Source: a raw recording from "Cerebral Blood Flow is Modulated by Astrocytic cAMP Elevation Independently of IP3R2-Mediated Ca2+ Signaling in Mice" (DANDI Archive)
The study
The authors ask whether raising cAMP in mouse cortical astrocytes, the cells that wrap the brain's blood vessels, changes vessel diameter, and whether this needs calcium release through IP3R2. cAMP is raised with bPAC, a bacterial enzyme that makes cAMP under blue light.

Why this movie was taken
It is one of many recordings, from a control mouse (comparison group for the bPAC mice) given a 200 ms blue-light pulse. Male C57BL/6j, 10 weeks, ketamine-xylazine anaesthesia; somatosensory cortex from above, one-photon macroscope. A red astrocyte calcium indicator brightens as calcium rises; vessels are dark; single cells are not resolved. Left: fluorescence, fixed contrast. Right: smoothed change from the first 14 s, -20% (black) to +20% (white), mid-grey none. Clip 0 to 89.4 s, 150 frames about 0.6 s apart, each averaging 3 raw frames; an excerpt of raw frames 255-704 of 1600. Blue light 14.2 to 14.4 s; the even flash then is light leaking into the camera. Blood volume, movement and bleaching also change brightness; motion and bleaching are uncorrected. No spatial scale; orientation may be rotated or mirrored.

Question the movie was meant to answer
Without the bPAC manipulation, does the astrocyte calcium signal or the appearance of vessels change after a brief blue-light pulse, and if so when and where?

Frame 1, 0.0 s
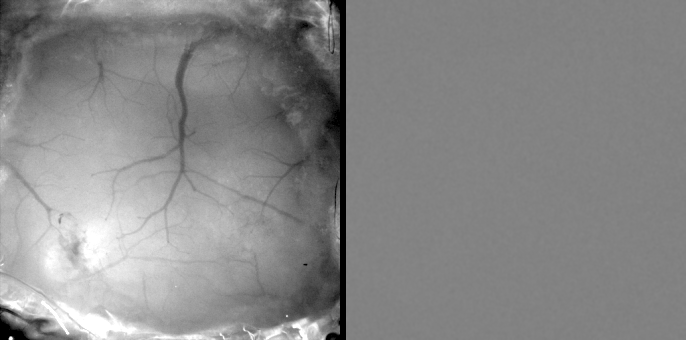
The astrocytes of the somatosensory cortex are at rest under ketamine-xylazine, and their calcium sits at its baseline: the change map is an even mid-grey, with no patch of cortex or vessel track standing out. The fluorescence is the pooled calcium indicator of many astrocytes, whose endfeet wrap the vessels. Pial vessels cross it as dark trees because haemoglobin absorbs light; one thick trunk divides into finer branches, though whether it is artery or vein cannot be told from shape alone. The intensely bright patch with a dark core beside a vessel is probably the site of virus injection, with dense expression or local tissue damage, so its brightness need not mean high calcium.

In other work, astrocyte calcium rises mostly when Gq-coupled receptors, such as those for noradrenaline, drive IP3 production and IP3R2 releases calcium from the endoplasmic reticulum. Ketamine-xylazine usually damps this, xylazine partly by suppressing noradrenaline release. Arteriolar smooth muscle sets vessel diameter, and astrocytes may influence it.

At 14.2 s, blue light will test this system without the bPAC manipulation. With no cyclase to make cAMP, any response would have to come from light itself, heating, spontaneous activity or blood volume.

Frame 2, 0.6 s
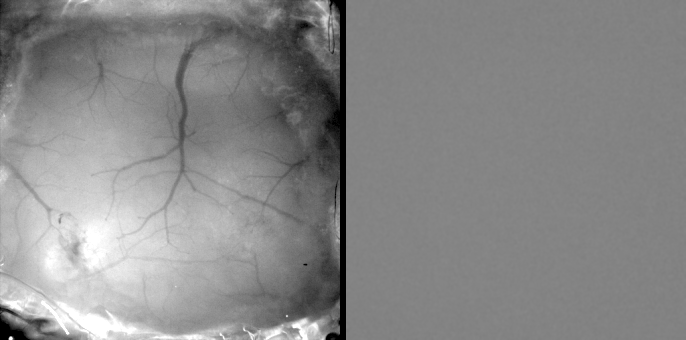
The astrocytes stay at rest: over this 0.6 s their pooled calcium signal holds at baseline, with the change map still an even mid-grey and no patch or vessel-shaped track rising out of it, even in the tissue around the large trunk. The pial vessels keep the same outlines and darkness, so neither their calibre nor the blood they hold changes visibly.

This says little about slower activity. In other work, astrocyte calcium events mediated by IP3R2 typically build and decay over seconds, and spontaneous arteriolar oscillations run near 0.1 Hz, so one 0.6 s step samples only a small part of either. Heartbeat and much of the breathing cycle are probably blurred within each averaged frame. What it does show is how small the frame-to-frame flicker is before the light, which sets the level a real response must exceed. Small calcium events in single cells or endfeet could still be lost in the pooled signal.

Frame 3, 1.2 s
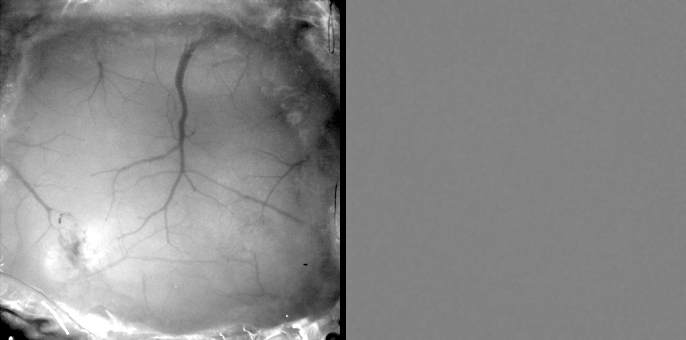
The astrocytes remain at rest, with no calcium event or vessel response visible over this step: the change map stays evenly mid-grey, and the pial trunk and its branches keep their calibre and darkness.

The tissue around the bright patch beside the vessel is as flat as the rest of the cortex. That steadiness fits dense indicator expression or old damage better than a calcium transient under way there, although steadily raised calcium would look the same, because the map shows only departures from each location's own average before the light. Mid-grey therefore means unchanged calcium, not necessarily low calcium.

The quiet is probably helped by xylazine's damping of noradrenaline release, but this recording has no awake comparison to test that.

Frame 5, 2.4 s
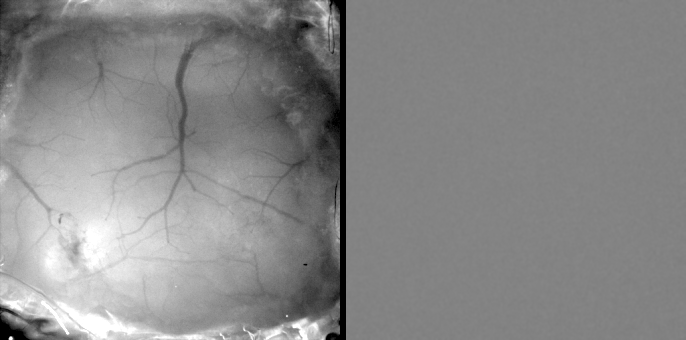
The astrocytes stay at their resting calcium level through a further 1.2 s, with no patch brightening or fading on the change map beyond the fine-grained flicker already seen. The pial trunk and its branches also hold their width and darkness, and no paired light and dark edges appear along them on the map, so neither dilation, constriction nor brain movement is large enough to detect.

The quiet stretch now spans 2.4 s, long enough that a fast, widespread astrocyte calcium rise, such as the noradrenaline-driven surges described in awake mice, would probably have begun to show if one had started early on. It is still only about a quarter of a 0.1 Hz vasomotor cycle, so slow swings in arteriolar tone or blood volume cannot be excluded.

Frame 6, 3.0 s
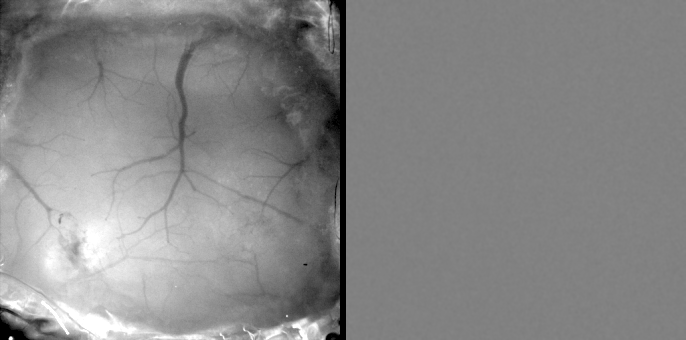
The astrocytes and vessels did not visibly change over this 0.6 s. Pooled astrocyte calcium stays at its resting level, and even the tissue around the lower branches of the trunk and the bright patch shows only fine flicker with no vessel-shaped pattern. The pial vessels also keep their calibre and darkness.

The map adds one constraint. It compares each location with its own average over the whole 14 s before the light, so an even mid-grey at 3.0 s means that calcium, blood volume and indicator brightness now lie close to that average. A large steady drift across the baseline, from bleaching or deepening anaesthesia for example, would probably have left these early frames uniformly lighter or darker. Drifts of a percent or so could still be hidden, as could brief local events later in the baseline.

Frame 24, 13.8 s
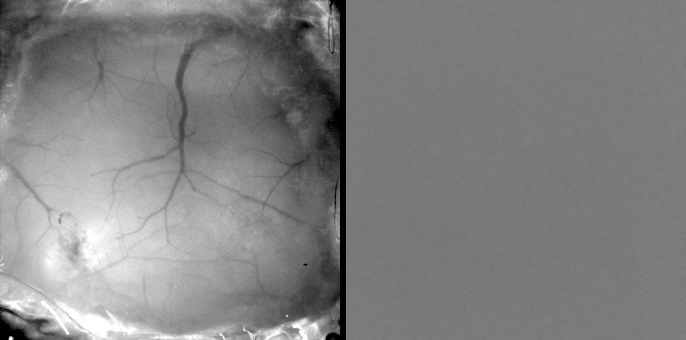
The astrocytes reach the end of the baseline without a calcium event, and the pial trunk and its branches keep their calibre and darkness. The cortex is about 1.2% dimmer than at 3.0 s, with no calcium front or vessel-shaped pattern. Part of this loss came abruptly: between 8.4 and 9.0 s the field dropped by roughly half a percent, and the drop was about as large beyond the edge of the cortex as within it. A loss that sudden, and shared by tissue without astrocytes, probably came from the illumination rather than from astrocytes or blood.

The rest of the decline is gradual and somewhat steeper in cortex than at the margin, which fits indicator bleaching. A slight rise in blood volume, which would absorb more light, or a small fall in calcium across the cortex could add to it. Because both the step and the drift precede the blue light, a similar step or slow dimming afterwards could not be credited to the pulse.

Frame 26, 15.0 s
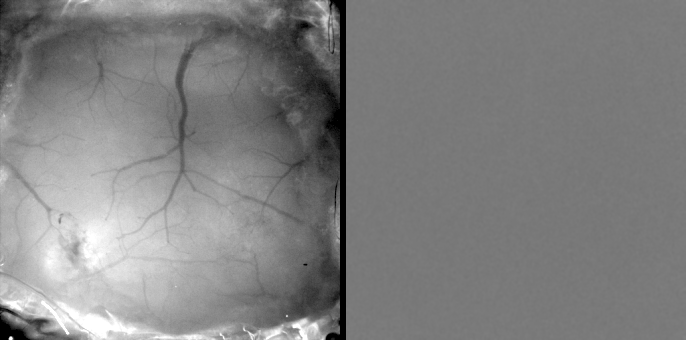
The astrocytes show no calcium response to the blue-light pulse within its first half second or so. The whole field brightens by a few percent at 14.4 s and is back at its pre-pulse level by 15.0 s. That rise spans tissue, vessels and non-cortical margin alike, and its start and end match the pulse, so it is blue light leaking into the camera. An IP3R2-driven calcium rise would probably build and fade over seconds.

The return also bears on the indicator. In other work, some red calcium indicators brighten under blue light without any calcium change, and no such effect outlasts the pulse visibly here. A small calcium change during the flash itself would be masked.

The pial trunk and its branches keep their calibre and darkness. This does not yet rule out a vascular response: strong blue light alone has dilated arterioles in naive mice in other work, and a change in smooth-muscle tone may need seconds to show.

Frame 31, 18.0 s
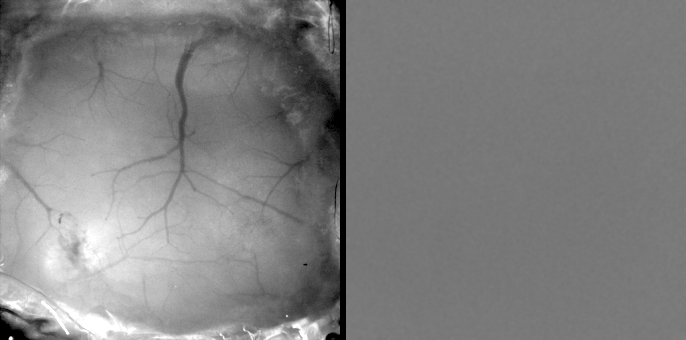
The astrocytes still give no visible calcium response about 3.6 s after the blue light ended. Their pooled signal stays near its pre-pulse level through 18.0 s, with only a field-wide flicker of a few tenths of a percent that goes both ways and no patch or spreading front, even around the bright patch. The pial trunk keeps its calibre to within about 1%. Averaged over these 3 s, its upper part is some 0.1-0.2% lighter than the cortex beside it. That is opposite to what a dilated, fuller vessel would do, and too small to separate from the trunk's own slow wander.

This window is more telling than the first half second. In other work, sensory-evoked arteriolar dilation usually starts within about a second and peaks within several, so a large, fast response of smooth muscle to light or heating would probably have begun to show. Any warming from so short a pulse has probably mostly dissipated by now. Slower changes in tone remain possible, as do dilations of a few percent in fine arterioles, or calcium events confined to single endfeet, which this view could miss.

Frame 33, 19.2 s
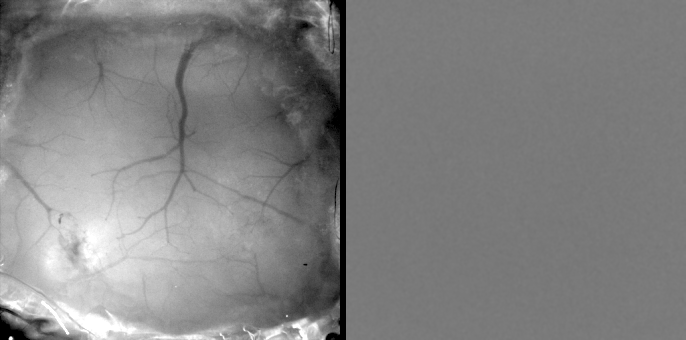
The astrocytes and vessels did not visibly change over this 1.2 s, which reaches 4.8 s after the blue light ended. Pooled astrocyte calcium stays at its pre-pulse level, with only the faint, field-wide flicker seen before, and the pial trunk and its branches keep their calibre and darkness.

The continued quiet makes a delayed, widespread IP3R2-type calcium rise a little less likely, but the comparison with bPAC mice needs a longer window. In other work, bPAC stays active for some seconds after a flash and the cAMP it makes can outlast the light by longer still, so a cAMP-driven effect could develop later than a direct response to light. The later frames from this control are therefore as important as these early ones, because they show how far calcium and vessel tone wander without the enzyme.

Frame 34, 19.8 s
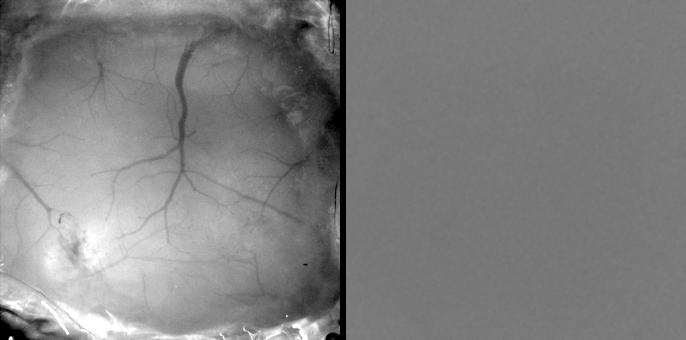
The astrocytes and vessels did not visibly change over this 0.6 s, which ends about 5.4 s after the blue light. Pooled astrocyte calcium stays near its pre-pulse level. The signal dips by about 0.2%, but it does so alike over cortex, vessels and margin, and no more around the trunk than elsewhere, so it is ordinary flicker rather than a local response.

The trunk, as the largest pial vessel, is a useful place to look for a change in smooth-muscle tone. A widening vessel would cover bright tissue at its edges with absorbing blood and should leave dark lines along its course, but none appears. This argues against a sizeable change in the trunk's calibre by now. If the trunk is a vein, however, it would probably dilate little and late, so its stability says less about the arterioles; in other work, blue light alone dilated surface arterioles while veins in the same field kept their diameter [PMC5290324].

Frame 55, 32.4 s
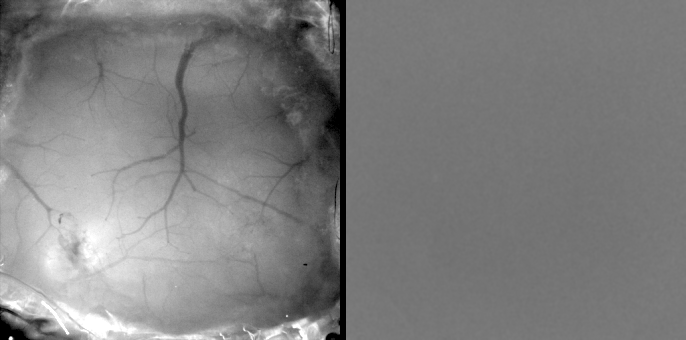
The astrocytes still show no widespread calcium response 18 s after the blue light, but one tiny focus beside the tip of a side branch of the trunk brightens. It starts at about 23 s, some 8 s after the pulse, climbs over roughly 7 s and then stays in place, about 0.7% above its surroundings. Its width is close to that of the trunk. This is a real local change, not flicker. It could be a slow calcium rise in one or a few astrocytes or their endfeet, or less absorbing blood where the branch probably dives into the cortex. Its late start and single location do not suggest a direct effect of light that reached the whole window, and similar spots come and go at various times in other control mice of this set.

Elsewhere the lower cortex is about half a percent dimmer than at 19.8 s, which fits the drift already present before the pulse. The trunk keeps its calibre; it and its side branch remain a tenth or two of a percent lighter than the tissue beside them, with no dark track.

In other work, functional hyperaemia peaks within several seconds, so a large, delayed dilation caused by light alone now looks unlikely.

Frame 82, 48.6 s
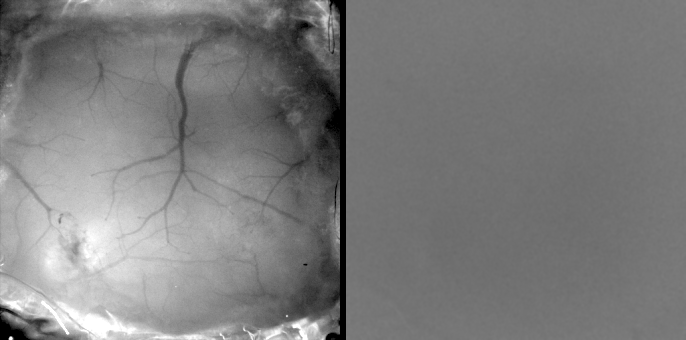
The small focus beside the side branch reaches its peak and begins to fade, while the astrocytes as a population still show no calcium rise 34 s after the blue light. The focus holds at about 0.7-0.8% above its surroundings until roughly 43 s, then falls to about half of that by 48.6 s without moving. A rise and fall over tens of seconds at one fixed point suits a slow local calcium event or a passing change in blood content at one vessel. It is long for a typical single astrocyte calcium transient, and the recording cannot separate the two.

The pooled signal has slipped by about 0.6% since 32.4 s, slightly more in the central and lower cortex than toward the margins. The loss all but stops between about 39 and 48 s, in cortex and non-cortical margin alike, so part of this drift is probably in the illumination. Bleaching should be strongest where excitation is strongest and could give the central bias; a slow rise in microvascular blood volume or a small fall in resting calcium would also be concentrated in cortex. The trunk's width is unchanged, which argues against a sizeable change in its tone.

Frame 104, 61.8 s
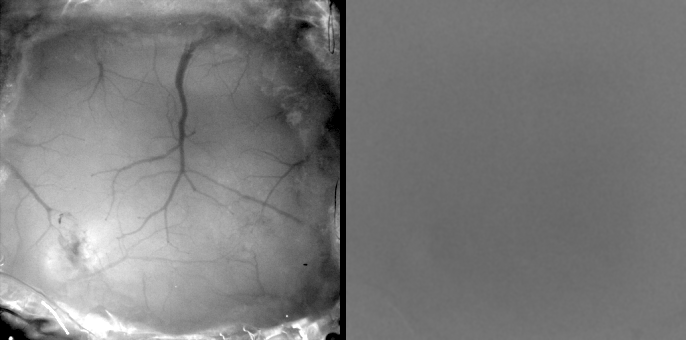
The small focus by the side branch dies away, and the astrocytes still show no widespread calcium rise about 47 s after the blue light. The focus has sunk into the noise by about 60 s, so the whole episode lasted some 35-40 s. Fainter spots appear meanwhile: a lighter one in lower cortex and a darker one near the upper edge of the cortex. Changes of both signs warn that such spots need not all be calcium; local blood content or specks on the window could contribute.

The pooled signal has slipped by about another 0.7% since 48.6 s, most clearly in the lower central cortex, without a moving front. The trunk keeps its calibre to within about 1%.

The dark core of the bright patch, and the tissue on its far side, dims less than the cortex next to it, but the brightest tissue on the near flank dims at least as much as its neighbours. Dense indicator is therefore not spared. The core may be damaged tissue, whose light is partly autofluorescence that bleaches little, or it may lack the perfusion and living astrocytes needed to share a slow physiological change. Uneven bleaching and slow physiological drift both remain possible, and neither shows timing tied to the pulse.

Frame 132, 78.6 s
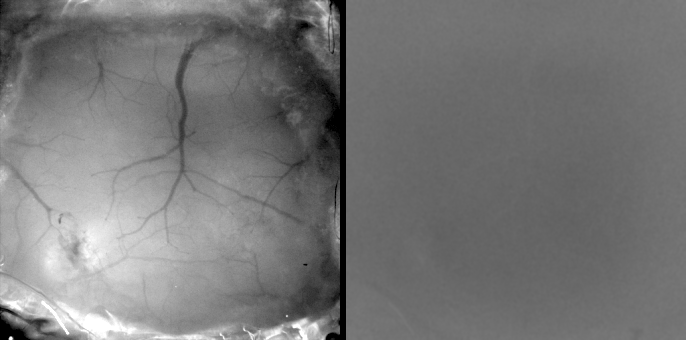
The astrocytes still show no calcium rise about 64 s after the blue light. Their pooled signal has slipped by roughly another 0.6% since 61.8 s, again mostly in central and lower cortex, with no front. The core of the bright patch continues to dim less than its surroundings, while its bright flank does not.

The pial tree now stands out a little more on the map: the upper trunk has gone from about 0.1% to about 0.25% lighter than the tissue beside it, and its branches follow. The trunk's width is unchanged to within 1% and the vessels have not measurably moved sideways, so narrowing or a tissue shift is a poor explanation for the line over the trunk. Light over the vessel, which contains no astrocytes, could simply fade less than the indicator in the cortex; slightly less absorbing blood is the main alternative. A separate light line along the non-cortical margin involves no vessel tone. The change is slow and has no timing that ties it to the pulse.

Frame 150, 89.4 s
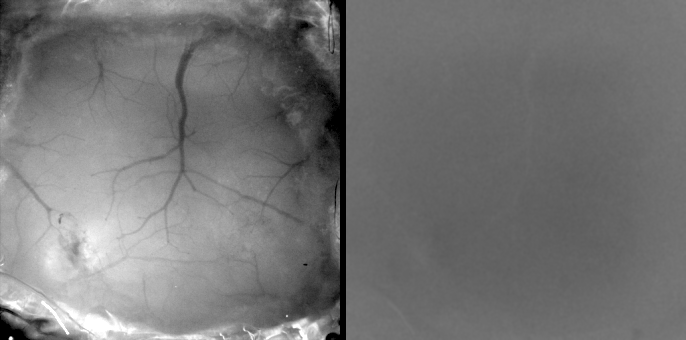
The astrocytes reach the end of the clip, 75 s after the blue light, without a visible widespread calcium rise. Their pooled signal has slipped by about another 0.4%, leaving central and lower cortex about 4.5% below baseline.

The light line along the trunk and its branches strengthens in the last two seconds, to about 0.45% over the upper trunk, while the trunk's width stays within about 1% of baseline and the vessels do not measurably shift. The descending branch measures perhaps 1-1.5% narrower, which uneven fading across so thin a vessel could mimic. Vessels fading less than the indicator around them would account for most of this, and in another recording of this mouse the same tree lightens steadily. The uneven growth here leaves room for a small change in blood content.

In this control, then, the pulse evoked no detectable widespread calcium response or sizeable pial dilation; the one clear local event, beside a side branch, began seconds later and faded. The slow dimming began before the light, and its spatial pattern closely resembles that in other control mice imaged the same way, which favours bleaching under a shared illumination pattern. Single-endfoot events and dilations of a few percent in fine arterioles could be missed, and one recording without an unlit comparison cannot exclude a weak, slow effect of light.

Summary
Cortical astrocytes wrap the vessels with endfeet. In other work, Gq-coupled receptors raise their calcium through IP3R2, while arteriolar smooth muscle sets vessel calibre. Here both systems stayed largely quiet under ketamine-xylazine. From 0 to 13.8 s the pooled astrocyte signal showed no calcium event, only about a percent of dimming, part of it an abrupt field-wide drop near 9 s that probably came from the illumination. The pial vessels kept their calibre. The 14.4 s flash was leaked light and was gone by 15.0 s.

No widespread calcium rise, spreading front or sizeable pial dilation followed through 89.4 s; the trunk's width held to about 1%. One tiny focus beside a side branch brightened from about 23 s, peaked between about 30 and 43 s at 0.7-0.8% above its surroundings, and faded by about 60 s. The cortex dimmed slowly, to roughly 4-5% below baseline in its central and lower parts, running from before the pulse to the end with no lasting step at the light. Bleaching is probably the main cause, because other control mice dim in nearly the same pattern, but rising blood volume or falling calcium could contribute. The trunk became very slightly lighter than the tissue beside it, by 0.1-0.2% from soon after the pulse and about 0.45% at the end.

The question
Partly answered. Without the bPAC manipulation, the pulse evoked no detectable widespread astrocyte calcium rise and no sizeable change in pial calibre. The frames at 15.0, 18.0 and 32.4 s show this for fast and intermediate delays, and those at 48.6 to 89.4 s for later ones. The same kind of recording from a bPAC mouse given a longer, 1 s pulse shows a large rise within seconds, so a response of that size would have been seen. Calcium during the flash itself is masked. The signal did change, by a slow, diffuse dimming that began before the light, and by one local brightening that began some 8 s after it; similar spots appear at various times in other controls, so a spontaneous origin is more likely. The faint lightening of the trunk is too small and too gradual to tie to the pulse. Single-endfoot events, dilations of a few percent in fine arterioles and a weak, slow light effect remain possible, because this is one recording without an unlit comparison.

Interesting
1. A focus about as wide as the trunk, beside the tip of a side branch, brightens and fades in place over 35-40 s. I am confident that it is real and local, but not of its cause: slow calcium in one or a few astrocytes or endfeet, or less blood where the branch probably dives. Fainter spots of both signs elsewhere argue for caution. Two-photon imaging of endfeet with a blood-plasma dye would separate these, and unlit recordings would show whether it is spontaneous.

2. The dark core of the bright patch dims less than neighbouring cortex (from 61.8 s), while its bright flank dims at least as much. The core may be damaged tissue with stable autofluorescence, or may lack the perfusion or living astrocytes that share a slow change. The difference is clear, its cause uncertain. Histology and reflectance imaging of haemoglobin would help.

3. The pial tree becomes relatively lighter, most clearly late (78.6 to 89.4 s). The trunk's stable width and the absence of a measurable shift favour light over vessels fading less than indicator in cortex; slightly less absorbing blood is possible, and narrowing of fine branches by 1-2% cannot be excluded. Confidence in a vascular cause is low. Line-scan diameters under two-photon microscopy would test it.

4. No widespread spontaneous calcium surge or obvious rhythmic vasomotion appears in 89 s. Anaesthesia may suppress noradrenaline release and vessel-tone oscillations; I am moderately sure of the quiet at this scale, less of its cause. Awake recordings, or reversing xylazine with atipamezole, would test it.

